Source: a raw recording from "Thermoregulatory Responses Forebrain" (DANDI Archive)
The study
Head-fixed larval zebrafish are warmed by a laser in a randomly fluctuating wave while forebrain activity is imaged by two-photon microscopy and the tail is tracked.

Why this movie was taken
It is one of many recordings collected plane by plane across fish; nobody chose it for what it shows, and it may be uneventful. Fish: 5 days old, mitfa -/-, elavl3-H2B:GCaMP6s, vglut2a-mCherry. One horizontal plane (25 of 30) of the dorsal forebrain, possibly with midbrain, autofluorescent skin or eyes. Left: green, nuclear GCaMP6s in nearly all neurons, brightening slowly with activity; magenta, a still mean image of mCherry in glutamatergic neurons. Right: GCaMP6s rise above each pixel's 30th percentile, scaled for noise; fine speckle is photon noise, and edges can flash with movement. 150 frames over 250 s, about 1.7 s each (4 raw frames averaged, then smoothed); no motion or bleaching correction. Raw pixels 1 µm. Temperature: 27.8 °C at 0 s, 29.9 at 40 s, 27.0 at 116 s, 28.8 at 144 s, 29.3 at 184 s, 28.0 at 220 s, 28.5 at 248 s, with smaller swings between. Tail movements: 5, 14, 27, 43-45, 57-61, 108, 128, 131-139, 183 s.

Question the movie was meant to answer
Does neuronal activity in this plane vary with temperature or tail movements, and if so where and when?

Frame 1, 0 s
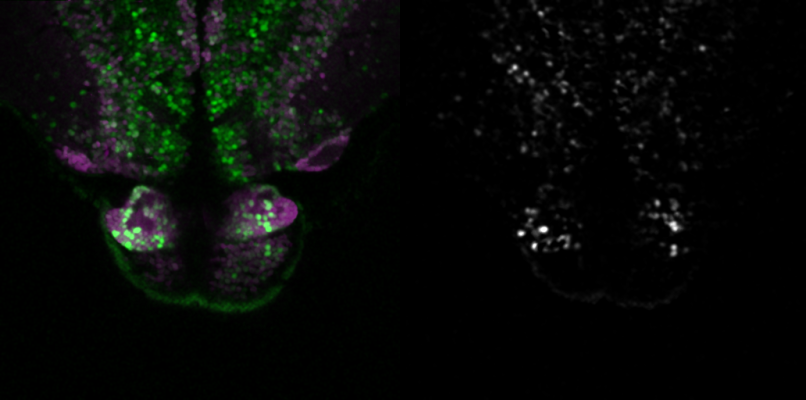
This plane most likely cuts the paired habenulae, the two compact lobes flanking the midline and rich in vglut2a-mCherry. The dorsal telencephalon would lie between them and the curved, autofluorescent skin at the front of the head, and the densely packed neurons behind would be dorsal diencephalon and midbrain, lining the midline with sparser cells and neuropil to the side. I infer these identities from layout and marker alone.

Habenular neurons are largely glutamatergic; they receive forebrain and sensory input and project to the interpeduncular nucleus and raphe, linking sensory and internal state to choice of behaviour. Other larval zebrafish work implicates the habenula in heat-guided navigation. Here, fluctuating warmth tests whether such cells encode temperature, its rate of change, or the swims it provokes. Because GCaMP6s sits in nuclei, it reports firing smoothed over seconds.

At 27.8 °C, before the first tail movement, a handful of nuclei in both habenulae already stand well above their own baselines, while midbrain signals are weaker, scattered and partly noise. This is probably ongoing habenular firing, although a response to scanning onset or fluorescence not yet bleached could also raise the first frame. One time point cannot link this activity to heat.

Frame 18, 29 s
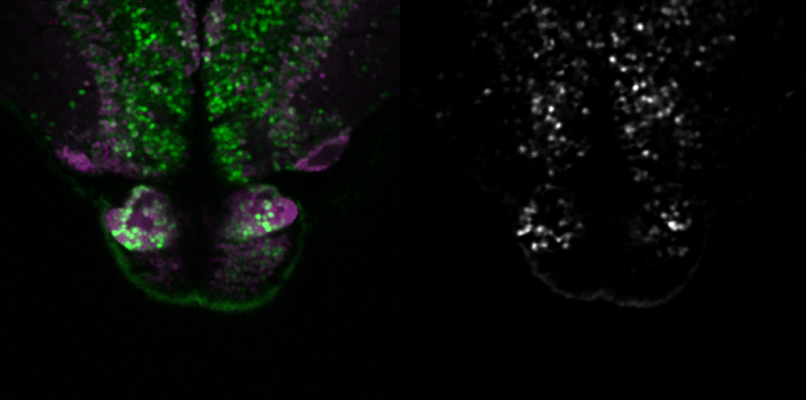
Many midbrain neurons on both sides of the midline switch on together between 23 and 29 s. H2B:GCaMP6s brightens in scores of separate nuclei that had stayed near baseline since about 10 s, lifting the midbrain as a whole by 20-30%. The tail moved at 27 s, so a volley of motor or arousal-related input is a plausible cause. The swim at 14 s brought no such rise. Around the 5 s swim only a few nuclei close to the midline, at the back of the field on both sides, fired strongly, peaking at 5-7 s; they were already brightening by 2-3 s, so the swim may not have driven them. The water is also warming, from about 28.4 to 29.0 °C, and nuclear calcium is too slow to separate the two causes. The skin rim brightens too, and forward nuclei seen through 23 s weaken or are lost, so the movement may have shifted the plane and exposed different cells.

Habenular neurons behave differently: they stay active throughout, with the strongest cells changing. One left habenular nucleus remains bright from 0 to about 18 s, then fades by 23 s. That persistence favours ongoing firing over a scanning-onset response in this cell, while the weak midbrain signal at 0 s did fade.

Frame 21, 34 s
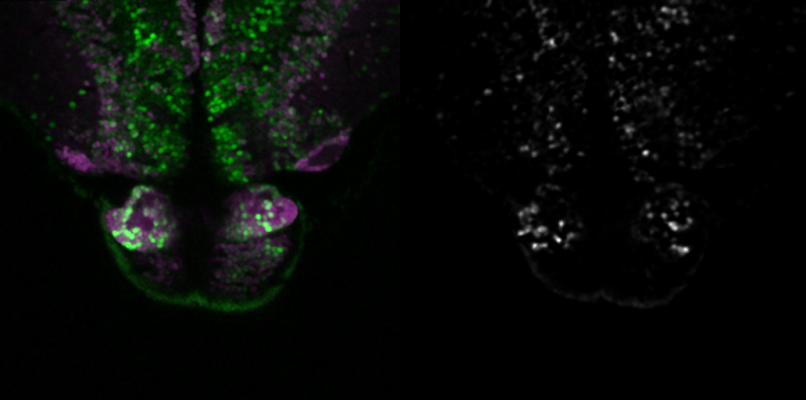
The midbrain neurons that brightened together are now quietening together. Their H2B:GCaMP6s signal holds from 29 to 30 s, then drops in most nuclei on both sides by 34 s, with no new tail movement. A brief volley around the 27 s swim, followed by calcium clearance and slow indicator decay, would produce this. Sustained drive by warmth fits poorly, because the water keeps warming, from 29.0 to about 29.4 °C, while these cells fall quiet.

Decay is uneven: a dense right midbrain group nearly returns to baseline, while one nucleus nearer the right habenula stays bright, probably because it fired longer. The skin rim dims too, so some of the shared rise and fall may be the brain shifting and settling back.

Habenular neurons keep their elevated signal. Just ahead of the right habenula, probably in the dorsal telencephalon, a small pair of nuclei brightens as the swim-related midbrain signal fades, suggesting local activity partly independent of the midbrain event.

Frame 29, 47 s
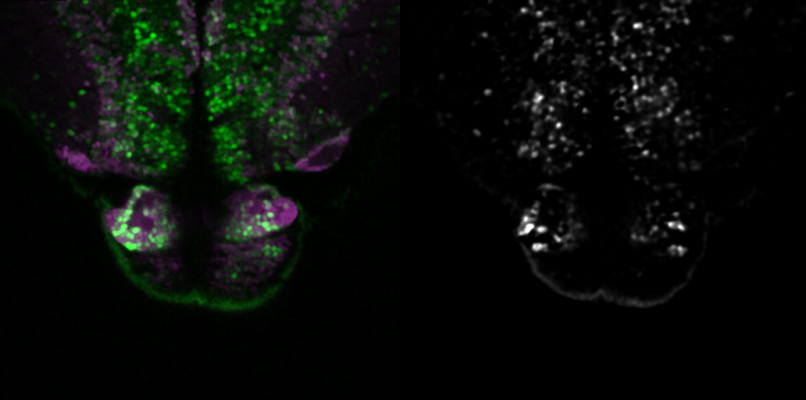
Midbrain neurons on both sides of the midline switch on together again, and the timing follows the tail more closely than the heat. Their H2B:GCaMP6s signal stays low from 39 to 42 s, around the 29.9 °C peak, then jumps by 45 s during the 43-45 s movement and holds at 47 s. This second match strengthens the idea of a motor or arousal-related volley and argues against simple coding of temperature level. Delayed heat input, or input from the slight cooling that has just begun, remains possible.

Within the left habenula, activity appears to shift: a forward chain of nuclei is strongest at 39-42 s, then a cluster at the outer edge takes over by 45 s. The skin rim brightens abruptly too, so displaced tissue probably explains part of this change and of the midbrain rise. The pair of probably telencephalic neurons just ahead of the right habenula stays bright.

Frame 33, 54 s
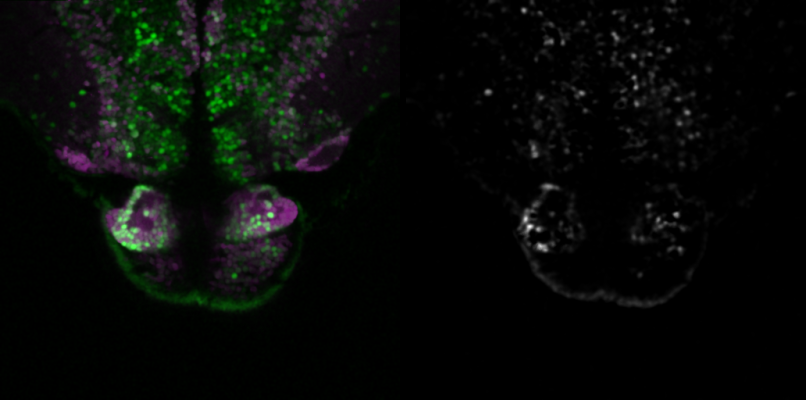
The midbrain neurons recruited around the 43-45 s movement are falling quiet together, as they did after the 27 s swim. Their H2B:GCaMP6s signal fades on both sides from 47 s and is weak in most nuclei by 52-54 s, with no tail movement. A repeated rise and decay over several seconds fits a brief volley followed by calcium clearance and slow indicator decay. The skin rim stays raised while these nuclei dim, so tissue settling back is a poorer explanation for this fall than for the earlier one, although falling heat input could still contribute.

Habenular activity declines more unevenly. The outer cluster in the left habenula weakens but remains active at 54 s, and the brightest outer nuclei on the right fade while a neighbour strengthens. Separate firing histories could produce this. However, the left habenula's hind margin brightens and nuclei appear to be replaced by gaps, so slow drift of the plane probably also contributes.

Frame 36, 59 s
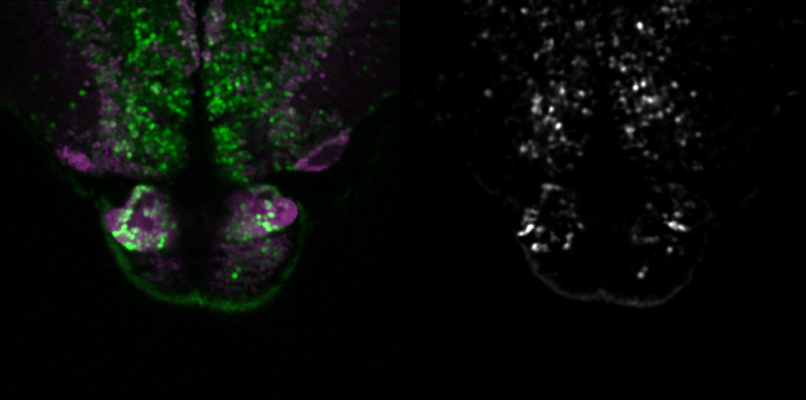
Midbrain neurons on both sides of the midline are switching on together for a third time, again with the tail. Their H2B:GCaMP6s signal is low at 54-55 s, rises in many nuclei at 57 s as the 57-61 s movement begins, and is still climbing at 59 s. The skin rim dims meanwhile, so displaced tissue explains this rise less well than the earlier ones, and a motor or arousal-related volley becomes the better reading. Heat does not separate cleanly here, because the water rewarms from 29.3 °C at 52 s to 29.7-29.8 °C by 56-60 s, although the larger warming of 30-40 s passed without a volley. One right-sided nucleus brightens by 55 s, perhaps firing before the swim, though temporal smoothing prevents a firm order.

Habenular neurons join more selectively: small groups at the outer forward edge of the left habenula and the outer side of the right intensify by 57-59 s, while several left neighbours fade. Their elongated signals may be merged nuclei or a local shift. A probable telencephalic neuron ahead of the right habenula also brightens by 57 s.

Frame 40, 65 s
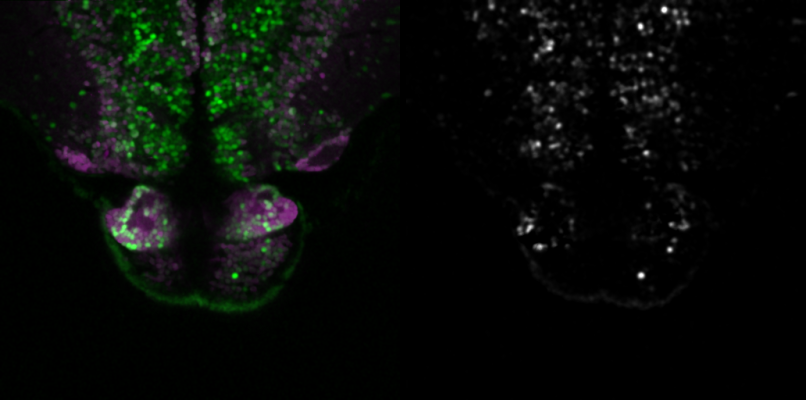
The third midbrain volley grows for as long as the fish swims and then subsides once the tail stops. H2B:GCaMP6s keeps climbing in nuclei on both sides of the midline to a peak at about 62 s, some 40% above resting level and the strongest bilateral response so far. It then falls, losing about two fifths of that rise by 65 s. Growth through the 57-61 s movement, then decline within seconds, fits input that lasts as long as the swim, although the turn from warming to cooling at 60-64 s could contribute.

This fall is smooth enough for calcium clearance and nuclear indicator decay. Elongated habenular signals on the outer right fragment over the same seconds, so a small plane shift may add a little, while some midbrain nuclei farther back stay bright.

Not every neuron follows. The probable telencephalic neuron ahead of the right habenula strengthens through 62 s and stays bright at 65 s, as does a nucleus at the forward end of the right midbrain group. These cells probably kept firing after the swim or were recruited later.

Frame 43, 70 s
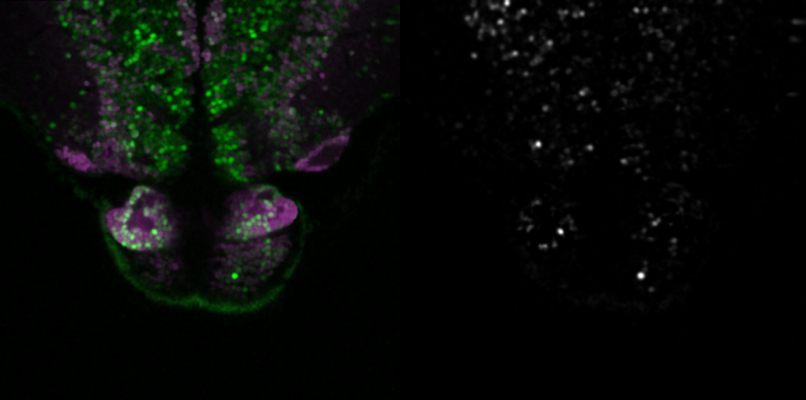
The third midbrain volley has largely ended, and a few neurons whose firing does not follow the tail now stand out. H2B:GCaMP6s fades in most nuclei on both sides from 65 to 70 s, with no movement since 61 s, as expected if swim-related input stops and nuclear calcium clears. The forward right midbrain nucleus that outlasted the swim fades with them, so it probably just decayed later.

Two small groups of neurons at the hind edge of the field, one on each side of the midline, do the opposite. They were quiet through the swim and roughly double their signal between 65 and 70 s, as the water slips from 29.8 to 29.3 °C. Their paired rise suggests shared input, perhaps related to cooling, though one rise cannot separate that from spontaneous activity. Neurons at the outer rear of the left midbrain brighten too.

One left midbrain nucleus near the habenula stays bright throughout. The probable telencephalic neuron also persists at more than three times its resting level while its neighbours change little, which favours firing in that cell.

In the left habenula, the outer cluster weakens as an inner forward nucleus brightens by 69 s. The skin rim also dims, so renewed plane drift may contribute to this exchange.

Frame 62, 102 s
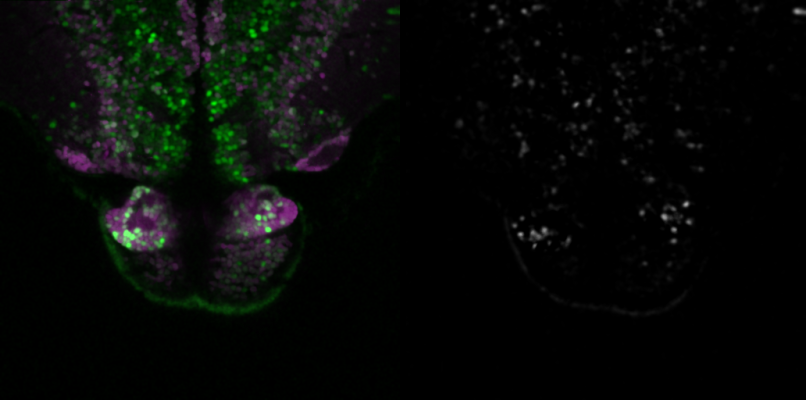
With the tail still since 61 s, midbrain neurons produce no volley comparable to the earlier three, which strengthens the link between those volleys and swimming. Midbrain H2B:GCaMP6s is scattered and weakest around 92-97 s.

The two small hind-edge groups, one on each side of the midline, again depart from the rest. They stay active after 70 s and strengthen to a second crest at 84-85 s, just as the water finishes a steep fall from 29.3 to 27.8 °C, then go quiet by 95-102 s as it rewarms to about 28.7 °C. The probable telencephalic neuron dips at 77 s, peaks at 84 s and fades by 90 s, with nearly the same timing. That makes cooling-related input a good candidate in both places. They were not equally active at 27.8 °C at the start, so this would not be a simple report of absolute temperature.

Habenular signal strengthens by 81 s, most clearly at the outer forward edge of the left lobe, and groups there and on the outer right remain bright to 102 s. No swim precedes this, so cooling-related input or the habenula's own ongoing firing, well known in resting larvae (PMC9450562), is likelier than motor drive. Between 87 and 92 s the pattern of habenular nuclei rearranges, so plane drift probably swaps some cells and makes single-cell histories there unsafe.

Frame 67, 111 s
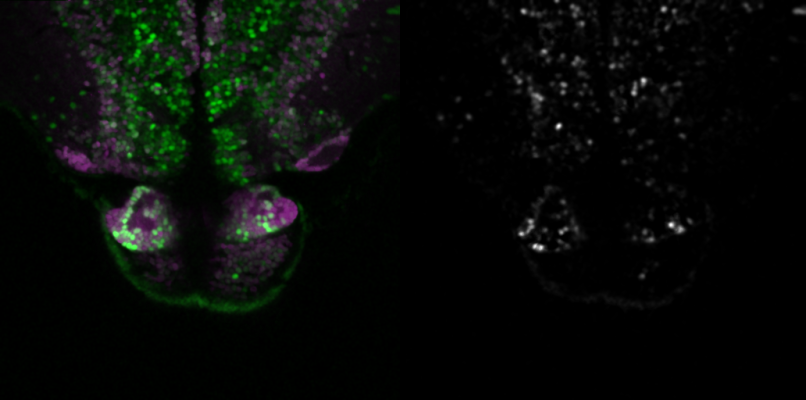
Midbrain neurons on both sides of the midline switch on together for a fourth time, ending the long quiet stretch around the single 108 s swim. Their H2B:GCaMP6s signal is sparse through 106 s, edges up at 107 s, and climbs in many nuclei by 109-111 s, more strongly on the left and mostly farther back, while several right midbrain nuclei nearer the habenula fade. The water is now cooling faster than at any other time so far, from 28.8 °C at 104 s to 27.2 °C at 112 s, whereas the 27 s volley came during warming. That favours motor- or arousal-related input over coding of temperature itself, although rapid cooling could add to this volley, or even help trigger both it and the swim. The hind-edge groups near the midline begin to brighten as well.

In the left habenula, one nucleus strengthens from 102 to 106 s, before the swim, so swimming probably did not trigger it. From 107 s the forward cluster gives way to signal tracing the lobe's margins, and the right lobe's activity moves to its forward edge. The skin rim changes too, so a plane shift probably drives much of this rearrangement. A probable telencephalic neuron ahead of the right habenula also appears by 109 s, through firing or this shift.

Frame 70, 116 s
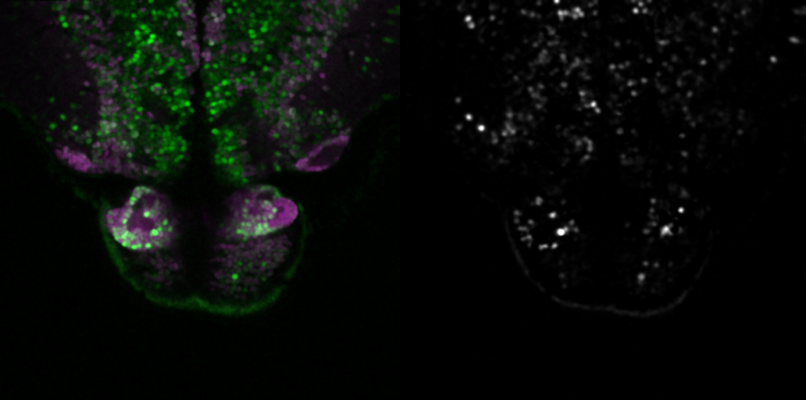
Small groups of neurons at the hind edge, one on each side of the midline, become strongly active as the water reaches its coolest point, 27.0 °C. H2B:GCaMP6s climbs to nearly four times its resting level on the left and more than twice on the right by 115-116 s. These same cells brightened around 70 and 84 s, also while the temperature fell and then with no swim. A cooling-related input is therefore a better explanation than a slow response to the 108 s swim, though not proved.

The fourth midbrain volley meanwhile breaks up unevenly. Several of its brightest nuclei on both sides fade between 111 and 114 s, as expected once swim-related drive ends, while other cells brighten by 114-116 s near the midline and at the outer left edge.

In the left habenula, an inner nucleus brightens sharply by 112 s and a more central one by 114 s, and both persist to 116 s while the outer and forward-edge groups weaken. Right habenular signal moves from the outer cluster to nuclei closer to the midline. Habenular cells probably take turns firing, but the loss of the left lobe's margin signal and the sharpening skin rim suggest that the plane is still settling. The probable telencephalic neuron remains active.

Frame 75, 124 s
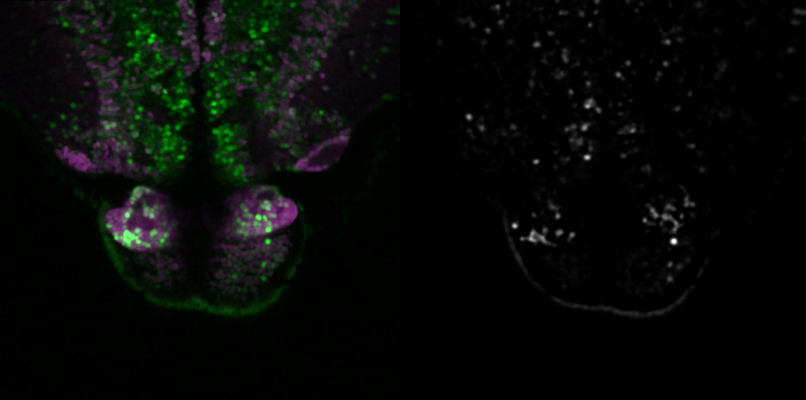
Midbrain neurons are sorting into those that fall silent and a smaller group near the midline that stays active. The paired hind-edge groups that peaked at the coolest point hold to about 119 s and then fade as the water rewarms from 27.0 to 28.0 °C, which again fits a cooling-related input. Two bright outer left nuclei fade too. An inner left cluster toward the habenula persists, however, and a few cells across the midline brighten slightly by 121-124 s. With no new swim, these late cells fit prolonged firing or a response as warming begins; this single turn cannot separate them.

In the left habenula, the bright inner nucleus fades steadily, as expected when firing stops, while forward outer cells strengthen from 119 s. Right habenular activity spreads through more cells by 122-124 s. Between 119 and 121 s, the probable telencephalic neuron ahead of it largely disappears and another, just beyond the lobe's forward edge, appears and brightens. The skin rim has brightened as well, so plane drift may contribute, and these changes are not clean evidence of recruitment by warmth.

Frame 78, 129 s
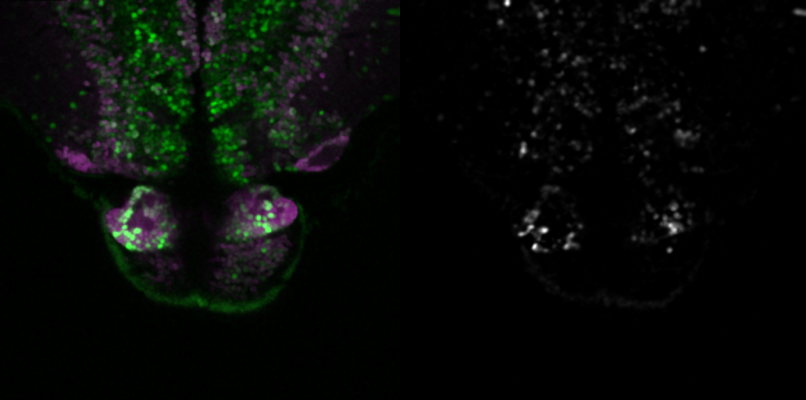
Midbrain neurons on both sides of the midline begin a fifth, so far weak, recruitment as the tail moves at 128 s. H2B:GCaMP6s is sparse at 126 s, then rises faintly in many scattered nuclei by 129 s, while the inner left cluster that outlasted the 108 s swim fades. This again fits motor- or arousal-related input, but the fish is also warming.

The plane probably shifts too. Between 126 and 128 s the bright nucleus just ahead of the right habenula vanishes, the skin rim dims and signal traces the left habenula's outer margin, too much at once for nuclear calcium alone.

Some cells are better evidence of firing. One left habenular nucleus brightens in place from 124 to 129 s, starting before the swim, so ongoing activity or warming-related input is likelier than motor drive. Small groups at the outer edges of the midbrain appear faintly at 126 s and strengthen, though temporal smoothing blurs whether they precede the swim.

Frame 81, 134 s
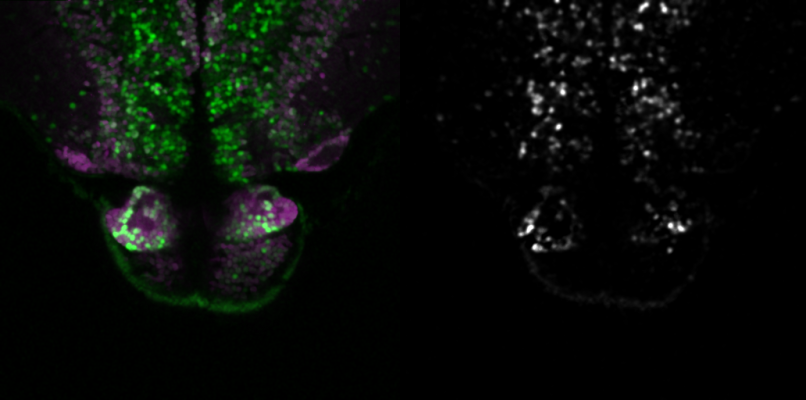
Midbrain neurons on both sides of the midline turn the weak recruitment of 129 s into a strong fifth volley as the tail moves again from 131 s. H2B:GCaMP6s rises modestly by 131 s, then steeply to 133-134 s, most strongly farther back, with less gain near the habenulae. Many nuclei brighten in place while the skin rim changes little, so real firing explains this rise better than plane drift. Its growth through the ongoing movement fits sustained motor- or arousal-related input. The temperature is almost flat, near 28.2-28.3 °C, whereas earlier volleys began during warming (27 s) and rapid cooling (108 s), which weighs against heat as the trigger.

Not all neurons join: a right outer midbrain group fades as the others rise, through either ended firing or inhibition. Habenular neurons show no comparable surge. The left habenular nucleus that brightened before the 128 s swim dims by 133 s, while outer-edge cells on both sides stay active, so habenular firing still looks only loosely tied to swimming.

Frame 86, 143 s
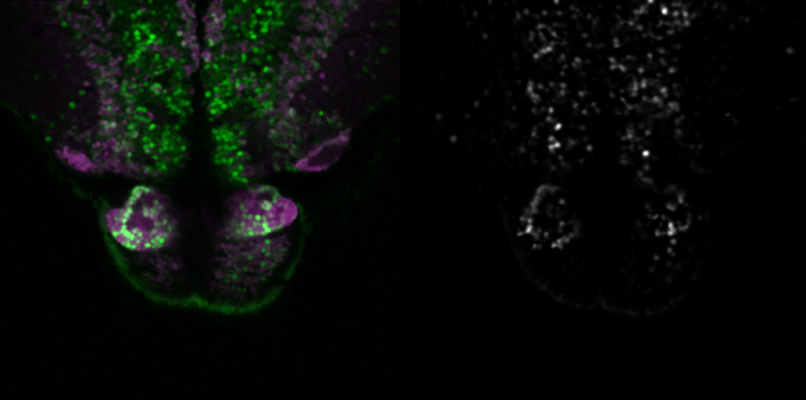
The fifth midbrain volley holds while the tail keeps moving and decays once it stops. H2B:GCaMP6s stays high on both sides from 134 to 139 s, starts to fade as the 131-139 s bout ends, and is much weaker by 143 s. The water warms steadily from about 28.3 to 28.8 °C over these seconds, so this fall fits loss of motor- or arousal-related drive better than coding of temperature.

A few midbrain neurons near the habenulae depart from the volley. One on the right brightens from 134 to 136 s and stays bright to 143 s; a left one brightens in place by 139-141 s. Both probably fire longer or later, perhaps with warming.

In the habenulae, outer and forward left cells weaken and the bright right pair breaks up. Between 138 and 139 s the skin rim dims and signal begins tracing the left lobe's outer and hind margins, so plane drift probably adds to these losses and to part of the midbrain fall.

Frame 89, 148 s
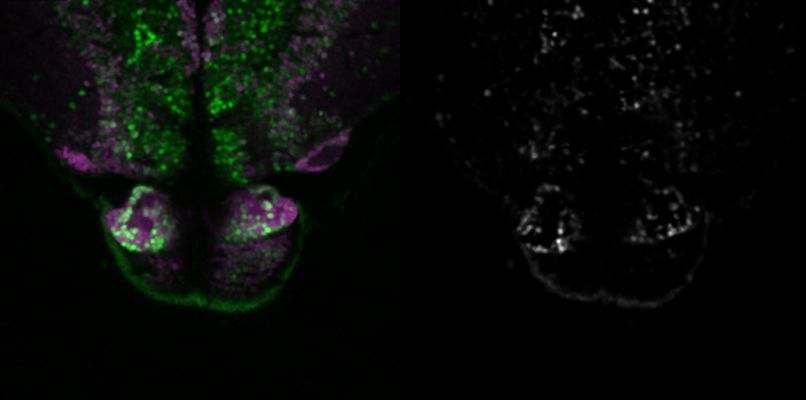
Midbrain neurons are finishing the fifth volley while habenular neurons on both sides appear to grow more active, so the two populations again part ways. With the tail still since 139 s, midbrain H2B:GCaMP6s thins on both sides to scattered nuclei by 146-148 s. The late right midbrain nucleus near the habenula dims in place, step by step from 143 to 148 s, and the late left ones fade by 146 s, as expected when firing stops and nuclear calcium clears. They therefore outlasted the volley only by several seconds.

In the left habenula, an inner cluster at the forward edge brightens roughly in place from 144 to 148 s, and signal spreads along the right lobe's forward edge toward the midline. No swim precedes this, so input related to the local warm peak (28.8 °C at 144 s) or spontaneous firing is likelier than motor drive. However, the gain is only a few percent across each lobe and the skin rim brightens alongside from 146 s. Throughout the recording so far, habenular signal has tended to rise when the plane shifts this way, so drift may account for much of it.

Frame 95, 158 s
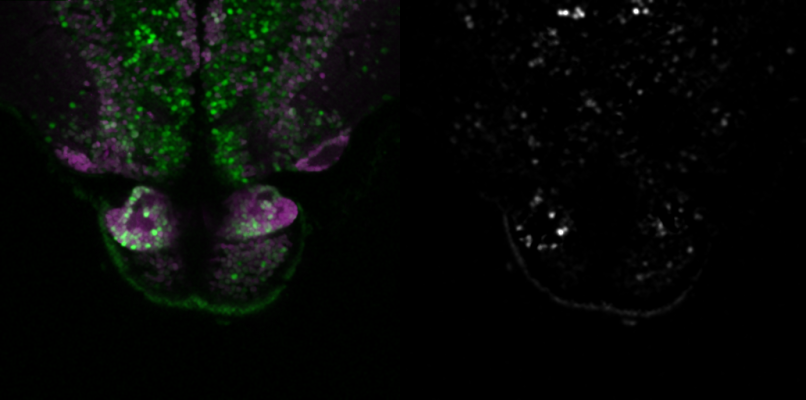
The two small hind-edge groups of midbrain neurons, one on each side of the midline, become strongly active without a swim. Their H2B:GCaMP6s signal, already raised at 148 s, climbs through 151-154 s to about four times its resting level and stays high to 158 s, while most other midbrain nuclei remain scattered and weak. The water is cooling from 28.7 to 28.1 °C. The same nuclei brightened as it cooled around 70, 84 and 116 s, so a cooling-related input, shared by both sides, is now the leading explanation. A spontaneous rhythm that happens to match the temperature swings is not excluded.

Habenular neurons narrow their activity. Outer and forward-edge groups fade on both sides between 149 and 153 s, so that gain at the warm peak was brief. In the left lobe, however, one inner nucleus brightens in place from 151 to 154 s, and a more central one appears at 153 s and strengthens to 158 s, probably through renewed firing; the inner one was also bright at the 116 s cool point. The skin rim dims alongside the early fading, then partly returns, and faint nuclei appear in the telencephalon, so plane drift probably contributes to the losses.

